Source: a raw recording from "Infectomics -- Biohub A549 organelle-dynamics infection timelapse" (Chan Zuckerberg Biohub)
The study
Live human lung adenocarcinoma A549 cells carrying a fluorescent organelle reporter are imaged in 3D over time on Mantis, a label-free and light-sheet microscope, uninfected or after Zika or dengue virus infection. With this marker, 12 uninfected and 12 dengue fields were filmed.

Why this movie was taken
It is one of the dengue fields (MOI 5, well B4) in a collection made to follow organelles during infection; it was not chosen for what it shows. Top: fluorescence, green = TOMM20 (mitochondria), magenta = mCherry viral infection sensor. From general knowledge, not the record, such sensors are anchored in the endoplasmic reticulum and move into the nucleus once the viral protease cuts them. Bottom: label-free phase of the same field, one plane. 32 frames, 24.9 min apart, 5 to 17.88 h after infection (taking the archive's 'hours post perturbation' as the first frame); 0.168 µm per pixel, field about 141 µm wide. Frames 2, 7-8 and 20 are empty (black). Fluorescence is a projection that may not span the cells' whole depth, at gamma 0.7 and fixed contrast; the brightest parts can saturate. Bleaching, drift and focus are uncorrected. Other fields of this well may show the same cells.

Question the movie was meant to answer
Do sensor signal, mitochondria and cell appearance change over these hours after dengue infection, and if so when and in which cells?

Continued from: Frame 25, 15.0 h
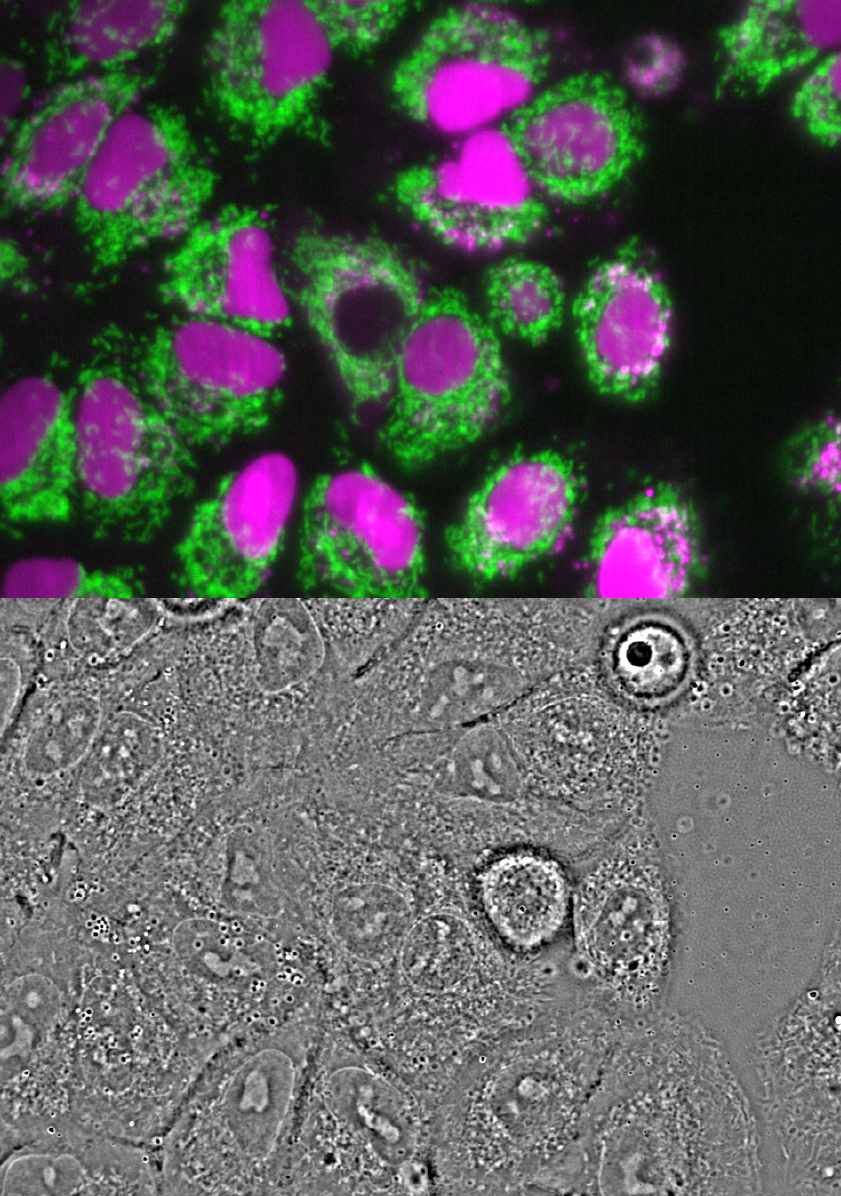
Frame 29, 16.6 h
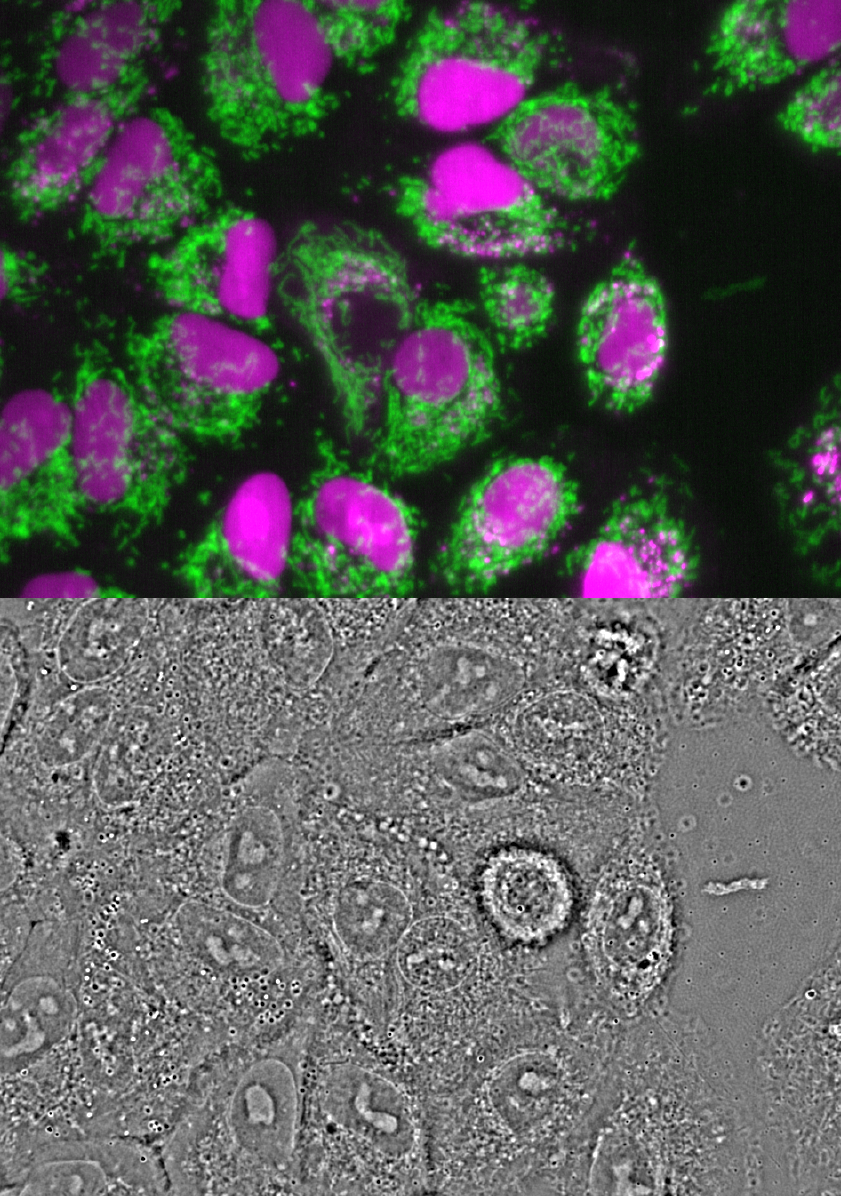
The long-thread cell keeps a filamentous mitochondrial network: distinct threads are back by 15.4 h and extend around its dark nucleus at 16.6 h. That supports a depth effect, not fragmentation, at 15.0 h. Sensor puncta gather beside this nucleus without nuclear accumulation; they are probably lysosomes or uncleaved sensor in membranes, so the cell may express the sensor yet remain uncleaved.

The dead edge cell holds its vacuolated sphere until 15.4 h, then collapses into granular debris by 15.8 h as its residual sensor fades. Membrane rupture, or secondary necrosis, would explain both. The compact cell remains round and its border is beaded again, reversing the earlier smoothing, but its mitochondria are still short, distinct tubules, which argues against death so far. The edge cell beside it now narrows and its margin roughens, perhaps through contraction and weakened adhesion.

The top-centre nuclei stay near saturation, and the lower one changes shape repeatedly. No other nucleus shows a convincing new sensor rise.

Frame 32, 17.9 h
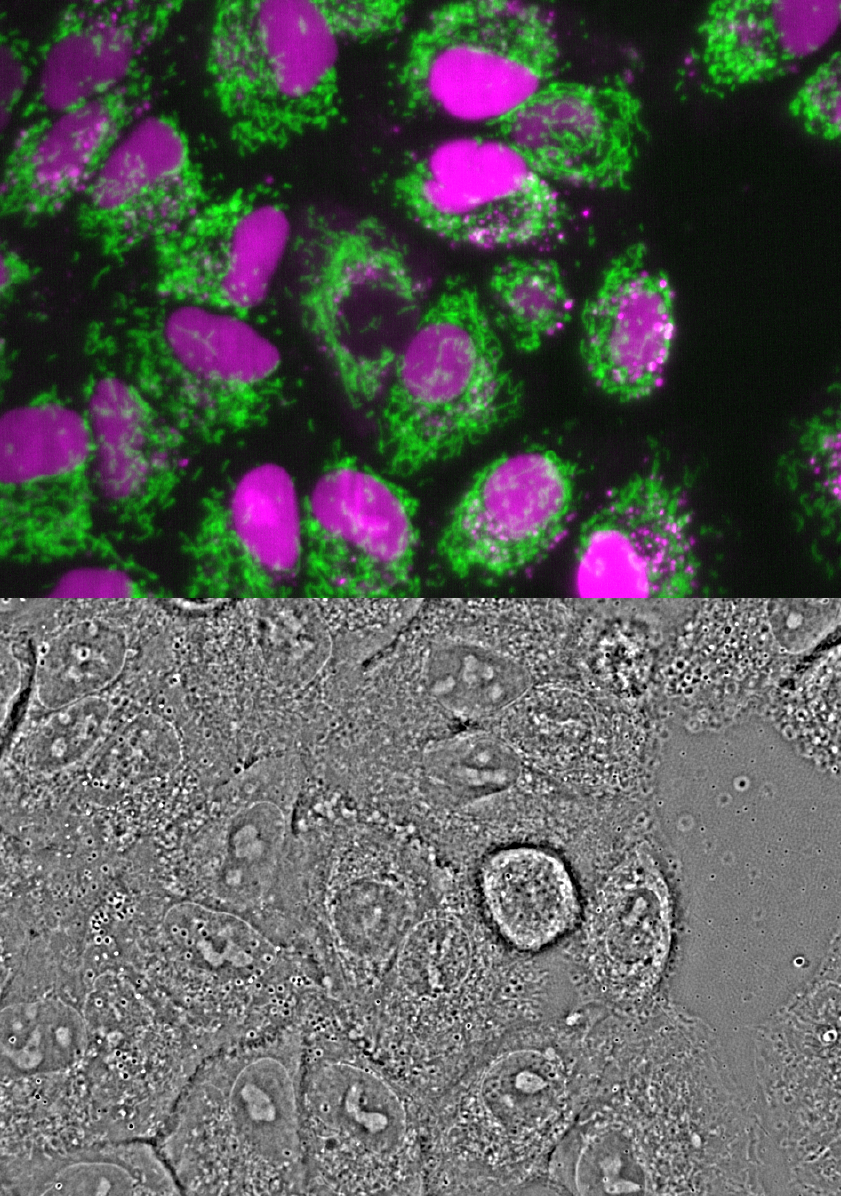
The compact cell begins to regain adhesion, making this contraction reversible so far rather than fatal. Its beaded border smooths by 17.0 h, pulls into a point by 17.5 h and is angular by 17.9 h, as expected if blebbing eases and new contacts pull on it. Its nuclear sensor reappears amid intact mitochondria, probably as the nucleus returns to the imaged depth, and a few sensor puncta now sit near its periphery, perhaps through outward lysosome transport. The neighbouring edge cell also smooths into a lens shape; its own peripheral puncta were there already. The dead cell's debris flattens and fades, probably by dispersal.

The long-thread cell keeps tubular mitochondria and a dark nucleus to the end. The top-centre nuclei remain near saturation, and no other nucleus clearly switches on. Their rise began at about 7 to 8 h, and was nearly complete by 11 h in the lower cell and after 13 h in the upper one. Sensor leaves the perinuclear haze as each nucleus fills, whereas cells in two uninfected fields keep it mostly outside the nucleus, so dengue cleavage is the likeliest cause. No viral protein was stained, so infection of these two cells is inferred rather than shown, and their mitochondria never collapse.

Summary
These A549 cells form a cohesive sheet whose members divide, contract, respread and die independently. TOMM20 marks mitochondria that motors reposition and fission and fusion reshape. The sensor should move from ER to nucleus when dengue protease cuts it.

At 5.0 h most nuclei already contain sensor, while the two top-centre cells hold it mainly around a dimmer nucleus. Their mitochondria shift to one side by 5.8 h and later spread again. One large cell is rounded at 6.2 h with short, scattered mitochondria, separates into daughters by 6.7 h, and has re-formed nuclei and networks by 8.3 h. From about 7 to 8 h the top-centre nuclei fill with sensor, the lower levelling by 11 h and the upper after 13 h, each about fourfold brighter by 11.6 h than at 6.7 h. One free-edge cell blebs at 10.8 h, probably by apoptosis, and falls apart by 15.8 h. A compact cell contracts and partly respreads repeatedly, rounding from 13.3 h and regaining corners by 17.9 h. Most mitochondria remain tubular.

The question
This movie answers it partly. Sensor changes most convincingly in the two top-centre cells, where the perinuclear haze fades as the nucleus fills; that redistribution favours cleavage over rising expression alone. The timing is close to a similar reporter, which began moving at about 8 h after dengue infection and did not move in mock cells (PMC9640912). Most other nuclei were filled before filming, rose roughly 1.5- to 2-fold by 8.3 h and then changed little; the long-thread nucleus stays dark. In two uninfected fields of this experiment most nuclei stay dark to the end, so nuclear sensor here is probably linked to dengue, although 5 h is early and baseline differences between wells cannot be excluded. Mitochondria show no lasting change linked to the sensor. That does not exclude infection, since dengue is reported both to elongate mitochondria (reviewed in PMC8073244) and to impair their fusion (PMC4696832). Blebbing deaths occur in this field, in two others of this well and in another dengue well, but none was seen in the two uninfected fields. The sample is small and fields of one well are not independent, so this is only a hint.

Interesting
1. The long-thread cell excludes sensor from its nucleus while its neighbours fill theirs, and matches uninfected cells. It may be uninfected, resistant or a low expresser; its puncta suggest some expression. I am confident of the difference, not its cause. Staining for NS3 and double-stranded RNA after filming, with an uncleavable sensor, would separate these.

2. Most nuclei are filled at 5.0 h but the top-centre pair fills hours later. Delayed entry or slower viral translation could explain the lag, or the earlier cells could have a different sensor baseline. The difference is clear, its cause is not. Filming from before infection, with uninfected and uncleavable-sensor cells in the same plate column, would decide.

3. The compact cell repeatedly contracts and blebs yet keeps tubular mitochondria. Unstable adhesion or cycling actomyosin tension could explain this, or sublethal stress. The reversibility is well supported, the mechanism is not. Myosin or ROCK inhibition with a live caspase reporter would distinguish them.

